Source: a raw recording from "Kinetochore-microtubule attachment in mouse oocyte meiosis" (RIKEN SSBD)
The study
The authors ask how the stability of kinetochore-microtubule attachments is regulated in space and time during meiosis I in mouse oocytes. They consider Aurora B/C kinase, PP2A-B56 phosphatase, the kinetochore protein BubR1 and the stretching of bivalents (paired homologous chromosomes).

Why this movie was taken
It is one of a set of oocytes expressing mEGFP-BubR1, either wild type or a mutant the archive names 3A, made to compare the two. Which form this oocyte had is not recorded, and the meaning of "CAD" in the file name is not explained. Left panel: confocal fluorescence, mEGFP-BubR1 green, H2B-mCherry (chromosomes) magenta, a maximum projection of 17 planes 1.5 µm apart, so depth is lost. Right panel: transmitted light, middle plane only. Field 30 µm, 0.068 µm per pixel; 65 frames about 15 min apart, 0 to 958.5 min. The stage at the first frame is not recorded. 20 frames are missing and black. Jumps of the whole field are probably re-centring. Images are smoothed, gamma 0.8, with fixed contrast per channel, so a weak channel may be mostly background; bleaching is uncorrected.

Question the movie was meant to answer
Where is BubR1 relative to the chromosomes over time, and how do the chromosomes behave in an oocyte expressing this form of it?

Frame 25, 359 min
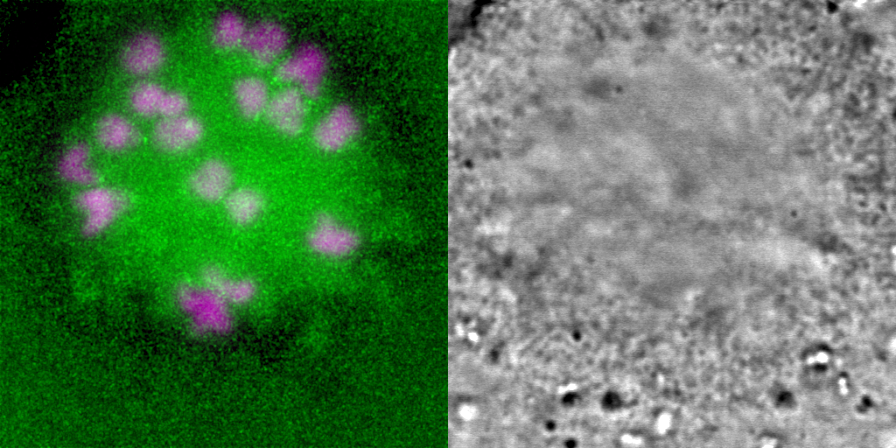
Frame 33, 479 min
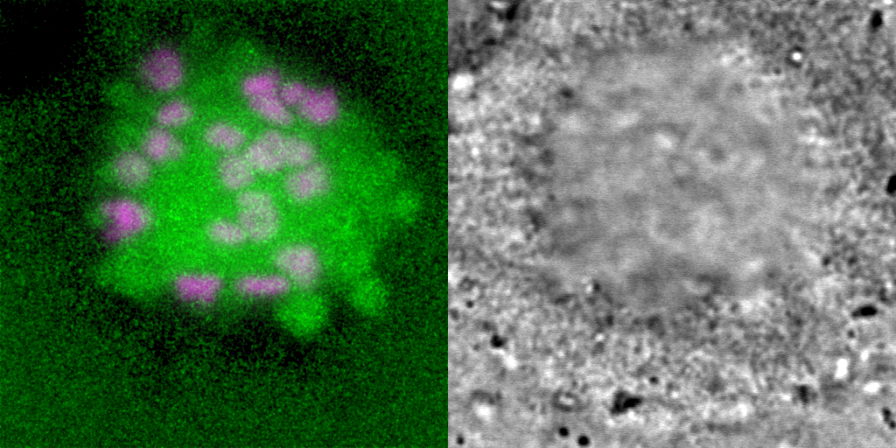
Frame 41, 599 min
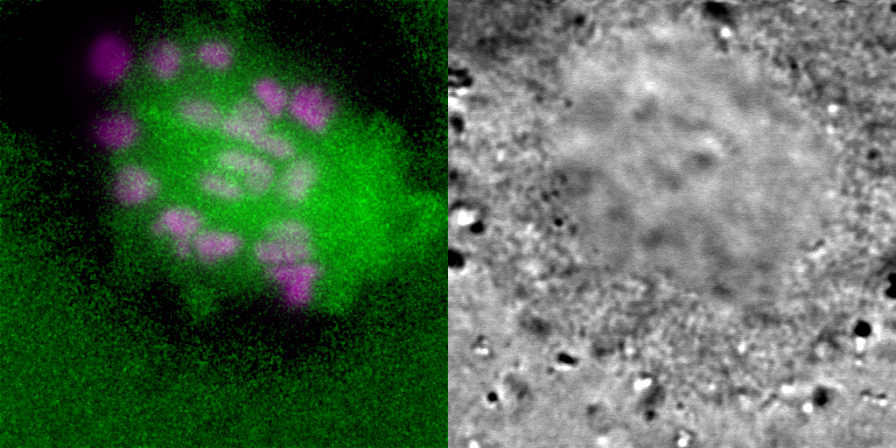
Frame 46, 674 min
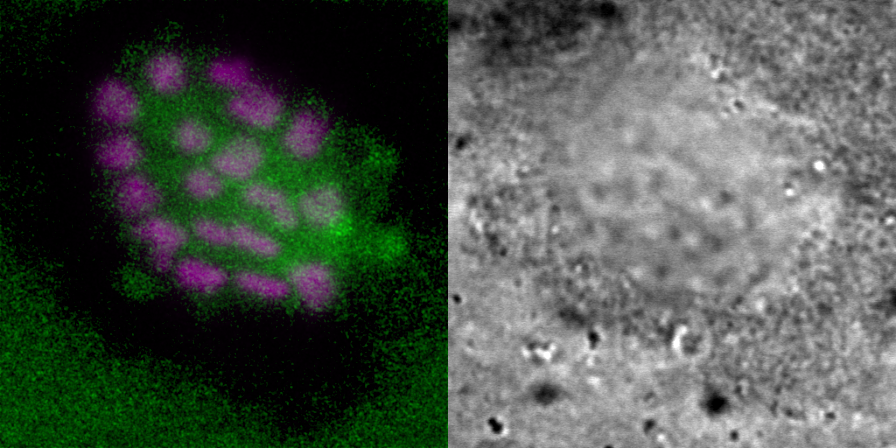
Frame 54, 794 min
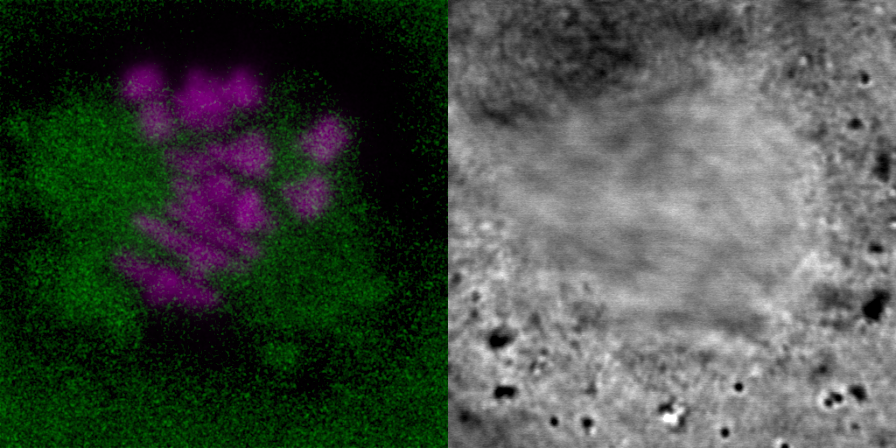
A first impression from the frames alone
Some bivalents align and lengthen locally before the whole spindle is bipolar. Lower-edge bivalents appear as nearly parallel rods about 3-4 µm long at 404-479 min. At 674-734 min, rods in the lower and central group look about 6-7 µm long and share an orientation, while other bivalents remain round on the rim and no band exists. Stretching normally indicates opposing pulls on homologous kinetochores. My inference is that small bipolar microtubule arrays formed around these bivalents first and that the global axis was later built on, or captured by, this local one. The final rods also lie at the lower end of the band, which fits a persistent local domain, but the frames do not establish that they are the same bivalents.

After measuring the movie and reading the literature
Chromosome pairs line up early, stretch much later
In this one mouse egg cell, chromosome pairs turn to share a direction at about the time the spindle region first lengthens, but most of their apparent early stretching is a matter of viewing angle, and clear stretching comes about five hours later.

The decisive tests, centromere distance and microtubule polarity in 3D, cannot be run on these images. What follows rests on chromosome shape and on the BubR1-coloured zone, which is inferred to be the spindle.

In meiosis I a ball of microtubules becomes a two-poled spindle, and each homologous pair is pulled out lengthwise. The first reader proposed that in this oocyte some pairs at the lower edge aligned and stretched first, in small local spindles, and that the global axis followed.

The parallel rods are real and lie a median of 8-9° from the zone's axis. The claimed lengthening is mostly not real. At 674 min, 0 of 5 segmented rods reach 6 µm (3.0-4.6 µm), while round pairs measure about 3 µm. The long objects are two striped rods end to end. Projection therefore produces most of the early length, though not the shared direction. Clear stretching, 6.8-7.6 µm, is seen at 794 min, with possible stretching from 734 min.

The zone's median aspect ratio rises from 1.06-1.18 at 330-374 min to 1.38 at 434 and 1.65 at 509 min. Transmitted light agrees only from about 509 min. Clear stretching in L20 thus follows elongation by roughly five to six hours. In 4 of 4 oocytes the first isolated segment of at least 5.5 µm appears once the ratio is 1.68 or more.

Several measurements go the other way. In L2 at 180 min, rods of 4.5 and 4.9 µm lie near the axis while the ratio is 1.17; L17 has 4.5-5.1 µm rods at 1.38-1.67. Some moderate lengthening may therefore precede marked elongation. In L20 the objects become ordered at 374 min (19 objects, p=0.001), one or two frames before elongation is clear. Both halves are ordered then, but at 404 min only the lower half is, with axes about 40° apart. Which came first is unresolved, so the local-spindle idea is unsupported rather than excluded.

Regional timing survives: long rods beside round pairs occur in L20 at 719-839 min and in 3 of 3 siblings. This resembles published work. In PMC12457643 elongation allows stretching, inner pairs are said to stretch earlier, and partly bipolar spindles hold both states. PMC12214816 places bipolarization before stable attachment, except when MPS1 is inhibited. The source paper was available only as an abstract.

L20's BubR1 form is unknown and it shows few kinetochore foci, so no genotype effect is claimed. What might be new, alignment just before elongation and long before stretching, rests on one oocyte.

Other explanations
1. Local small bipolar arrays first, global axis later built on them (first reader): about 8%. For: alignment at 374 min slightly before measured elongation; stronger lower-half order at 404 and 659-674 min; the L2 frame at ratio 1.17. Against: no clear lengthening in L20 for hours after elongation; both halves ordered at 374 min; no microtubule evidence.
2. Projection (edge-on rings, end-to-end rows): accounts for most apparent length up to 689 min and probably 719 (about 85%). It does not explain shared orientation or the 794 min stretch.
3. Regional biorientation on one partly bipolar spindle, some bivalents stretching first: compatible with the main explanation, about 70% for 734-839 min. Inner-first order cannot be tested in projection; stretched rods here reach the lower edge.
4. A bipolar axis already present in depth or unseen before 374 min, which aligned the bivalents: about 15%, compatible with the main explanation.
5. Drift, missing frames, bleaching: under 5% for angles and lengths; 20 black frames prevent tracking.

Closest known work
Nearest: PMC12457643 (Kif11 haploinsufficiency, EMBO Rep 2025; passages read). Same: mouse oocyte MI; spherical spindle elongates, elongation lets homologues be stretched; a partly bipolar spindle holds stretched chromosomes in one region and unstretched in another. It cites Takenouchi 2024 (not opened) that inner chromosomes stretch earlier. Differs: microtubule and kinetochore markers, Kif11 dose, 3D. Left as new: only the unresolved order of alignment and elongation in one slow oocyte.
PMC12214816 (MPS1, EMBO J 2025; passages read). Same: bipolarization first, stable attachment second; under MPS1 inhibition delayed bipolarization depends on stably attached kinetochores, the closest form of the reader's idea. Differs: whole-spindle measurements, no local mini-spindles.
PMC7253481 (Prc1-rich kinetochores, 2020; passages read). Kinetochores promote bipolarization; an MI spindle above a 3D ratio of 1.2 with a smooth surface counts as bipolar. Differs: no rod-level tracking.
PMC4608789 (Drosophila; abstract only). Chromosome-microtubule interactions start spindle assembly; different organism.

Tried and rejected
Automatic rod counts as evidence of lengthening: watershed splits striped rods and fuses neighbours, so pixel views and profiles were added; several profiles are clipped by neighbours, and the 13.9 µm trace at 839 min is overlapping rods. Wide segments (minor axis 2.2 µm or more, e.g. 5.9 µm at 404 and 5.3 µm at 614 min) were excluded as fused neighbours. Integrated intensity per rod cannot count bivalents in a maximum projection. The mask axis fails after 794 min when the zone splits into lobes; weighted moments were used. Texture angles at 374 min (11° and 15°) suggested near-identical axes in both halves; the object test gives 6° and 24°, so that agreement was overstated in my first draft. Kinetochore foci: 0-6 above 6 SD in L20 to 794 min against 15-36 in siblings; 18 at 839 min are in very weak green.

